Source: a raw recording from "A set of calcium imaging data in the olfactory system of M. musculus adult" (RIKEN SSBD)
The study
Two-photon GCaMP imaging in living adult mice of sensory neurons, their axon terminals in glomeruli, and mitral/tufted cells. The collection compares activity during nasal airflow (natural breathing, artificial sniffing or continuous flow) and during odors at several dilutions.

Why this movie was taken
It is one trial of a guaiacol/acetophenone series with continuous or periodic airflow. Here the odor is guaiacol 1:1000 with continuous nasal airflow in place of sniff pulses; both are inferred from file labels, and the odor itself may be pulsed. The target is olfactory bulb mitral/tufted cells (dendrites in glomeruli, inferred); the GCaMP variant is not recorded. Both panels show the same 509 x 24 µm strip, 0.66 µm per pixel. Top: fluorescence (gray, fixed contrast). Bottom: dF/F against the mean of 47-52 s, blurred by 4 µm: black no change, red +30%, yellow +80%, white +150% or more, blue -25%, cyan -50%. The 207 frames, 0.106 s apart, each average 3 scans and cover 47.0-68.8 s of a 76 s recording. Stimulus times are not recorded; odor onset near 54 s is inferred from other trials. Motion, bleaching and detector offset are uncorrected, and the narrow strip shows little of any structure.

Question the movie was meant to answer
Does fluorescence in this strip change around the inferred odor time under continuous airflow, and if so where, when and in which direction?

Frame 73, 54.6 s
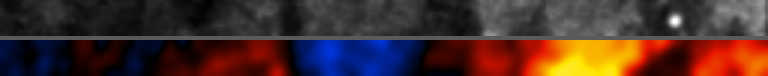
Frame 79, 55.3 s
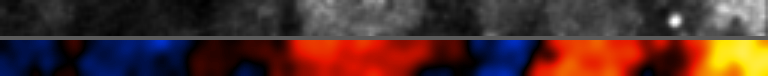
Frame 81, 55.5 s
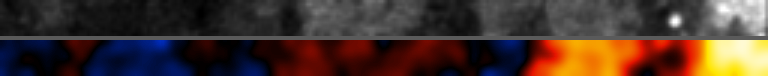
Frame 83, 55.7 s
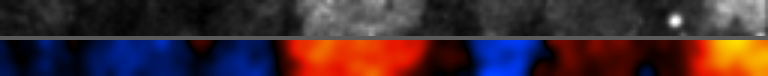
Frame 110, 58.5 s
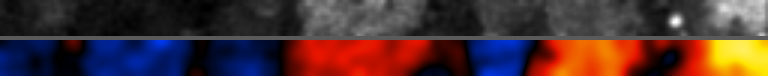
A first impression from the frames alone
Neighbouring glomeruli cycle in opposed phases during guaiacol although airflow is continuous. From 54.6 s to about 60.5 s the soma-side tufts and the larger patch each cycle at about 0.6 s, roughly half a cycle apart. At 55.5 and 58.5 s the soma-side tufts are high and the larger patch is low in its own cycle. At 55.7 and 58.1 s this is reversed. The kymograph shows the larger patch alternating throughout this period and not before it. According to the notes, the same glomeruli swing together under periodic airflow, so the odor appears to change their relative phase. Inference: slow excitation of the larger patch is interrupted by phasic inhibition, or by loss of drive, at each odor pulse. A pure delay of about 0.3 s in sensory input would also give opposed phases.

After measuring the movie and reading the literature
Odor pulses briefly dim one steadily excited glomerulus
In a mouse's olfactory bulb, pulses of guaiacol excited two presumed glomeruli each time while a neighbour, though strongly excited overall, dimmed at every pulse and stayed bright once the pulses stopped; this was seen in both steady-airflow trials opened.

What could not be tested comes first: there are no stimulus or breathing traces, no blank, no change of pulse interval and no receptor-axon imaging, so the cause is open.

Sniffing makes glomeruli of the olfactory bulb pulse, and odors are thought to shift when in the cycle each peaks. Here airflow was held steady while guaiacol was given, apparently as ten pulses 0.6 s apart (inferred; a check has no traces). The first reader saw neighbours cycling in opposition. They do.

Before odor nothing cycles. During it the two tufts beside the bright spot rise with each pulse, while the larger patch cycles 188 degrees away, and 185 in the replicate. Troughs match pulses in 20 of 20 events over two trials; correlation is -0.94 in both. The patch shares one phase, motion is under 0.2 um, and the dark gap beside it follows the tufts. Averaging three scans blurs timing but cannot invert one region against another.

A late response could look the same, since 0.3 s is half of 0.6 s. The ends of the train argue against it. The patch first drops below baseline (-0.32, -0.29), lower than any of 62 baseline windows. Peaks followed by another pulse fall by 0.32-0.62, 18 of 18; the last in each trial falls by only 0.08 and 0.02, and the patch stays at 0.71 and 0.78 for over 2 s. A sustained step minus pulses explains 91% and 90% of variance; a step plus delayed pulses, 64% and 68%.

Three results count against this. Delayed pulses plus a free off-rebound reach 89% and 86% (91% and 87% with an extra first dip), close behind with more parameters. In the main movie the dip starts about 0.3 s before the tufts rise. With periodic sniffs the lag under guaiacol is 129-135 degrees, not 180.

Acetophenone, same flow, gives the patch only a slight in-phase ripple (1 trial). The claim covers one patch, one odor, two trials.

My reading, about 70%, is sustained guaiacol excitation interrupted at each pulse. Bulbar inhibition, inhibited receptor neurons, or different cells mixed in one patch are not separable.

The probable source, Iwata et al. 2017, could not be opened; a later paper says it found odor-evoked phase shifts that depend on mechanical input, and the file label suggests these trials are in Fig. 8 or S8. The nearest paper opened reports inhalation-linked suppression in mitral/tufted cells. What remains is its combination with sustained excitation under steady flow, not found in passages read; two relevant papers were closed.

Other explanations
1. Delayed excitation (about 0.45-0.55 s in the fits) plus an off-rebound that happens to reach the same level as the peaks: R2 0.886 and 0.855, or 0.908 and 0.870 with an added first-pulse dip. It needs 2-3 more parameters and a coincidence of levels in both trials. About 18%.
2. Pure delay of sensory input, as the first reader offered. For: rises come 0.3-0.4 s after the tufts. Against: initial dip, sustained plateau, R2 0.635 and 0.683. About 5%.
3. Optical, detector, motion or averaging artefact. Against: gap in phase with tufts, motion under 0.2 um, uniform phase, odor-specific. About 2%.
4. Mechanical effect of the valve. Against: acetophenone, same flow label, gives no antiphase. No blank, so a share is possible. About 5%.
Within the main account: mixture of suppressed and excited cells inside one patch, versus opposite signals in the same cells; not resolvable here.

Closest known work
Nearest opened: PMC6597857 Short & Wachowiak 2019. Same: inhalation-linked phasic suppression in M/T GCaMP under artificial inhalation (9% of mitral, 2% of superficial tufted cell-odor pairs); it says more was seen at 2 Hz by Economo 2016. Left as new: pulse-locked suppression on top of sustained excitation in one patch under continuous flow, opposed to neighbours; not found in passages read.
- Iwata et al. 2017 (no PMC id; not opened; via PMC12506969, opened). Same: odor shifts glomerular phase. Differs: summary has no pulse-subtraction signature.
- PMC8059884 Moran 2021 (opened). Same: tonic, slowly decaying, suppressive and biphasic glutamate drive; suppression mostly inherited from input. Differs: no opposed neighbours in passages read.
- PMC8578712 (opened): M/T suppression survives GABA-B block.
- PMC9145232 Dasgupta 2022 (opened): M/T coupling to 2 Hz odor pulses, changed by GABA block. Differs: electrophysiology, no opposed glomeruli in passages read.
- PMC13066794 (opened): persistent post-odor activity anticorrelated with ON responses; supports off-rebound as a rival.
- PMC7335155 (opened): receptor-neuron antagonism.
- Economo 2016 PMC6474342 and Diaz-Quesada 2018 PMC5830510: not in the open collection; either may contain the pattern.

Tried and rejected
- Antiphase as bleed-through, motion, repeated frames or saturation: rejected.
- 'Swing together under periodic airflow': true only before odor (12-15 deg); 129-135 deg during guaiacol.
- Step plus delayed pulses: rejected in checks. Hybrid with off-rebound: close, not rejected outright.
- The BIC differences of 169 and 137 in a check treated frames as independent and used a narrow grid; a check replaces them.
- First-dip and last-pulse tests in periodic movies: not informative, because sniffing continues (9-12 of 62 baseline windows as low). The post-odor mean there is above the odor mean (0.55 v 0.17, 0.51 v 0.18), also higher in the continuous movies (0.70 v 0.41, 0.73 v 0.53): agrees with subtraction or with rebound.
- Phase-randomised p at zero lag is not significant in periodic trials (0.29, 0.21), as expected for a lag near 130 deg; cycle lags 101-154 and 122-153 deg.
- Linear sum of airflow and odor responses for periodic flow: not tested.
- Bright-spot motion in _89 unreliable, pulled by tuft brightness.
- First script failed on an import.

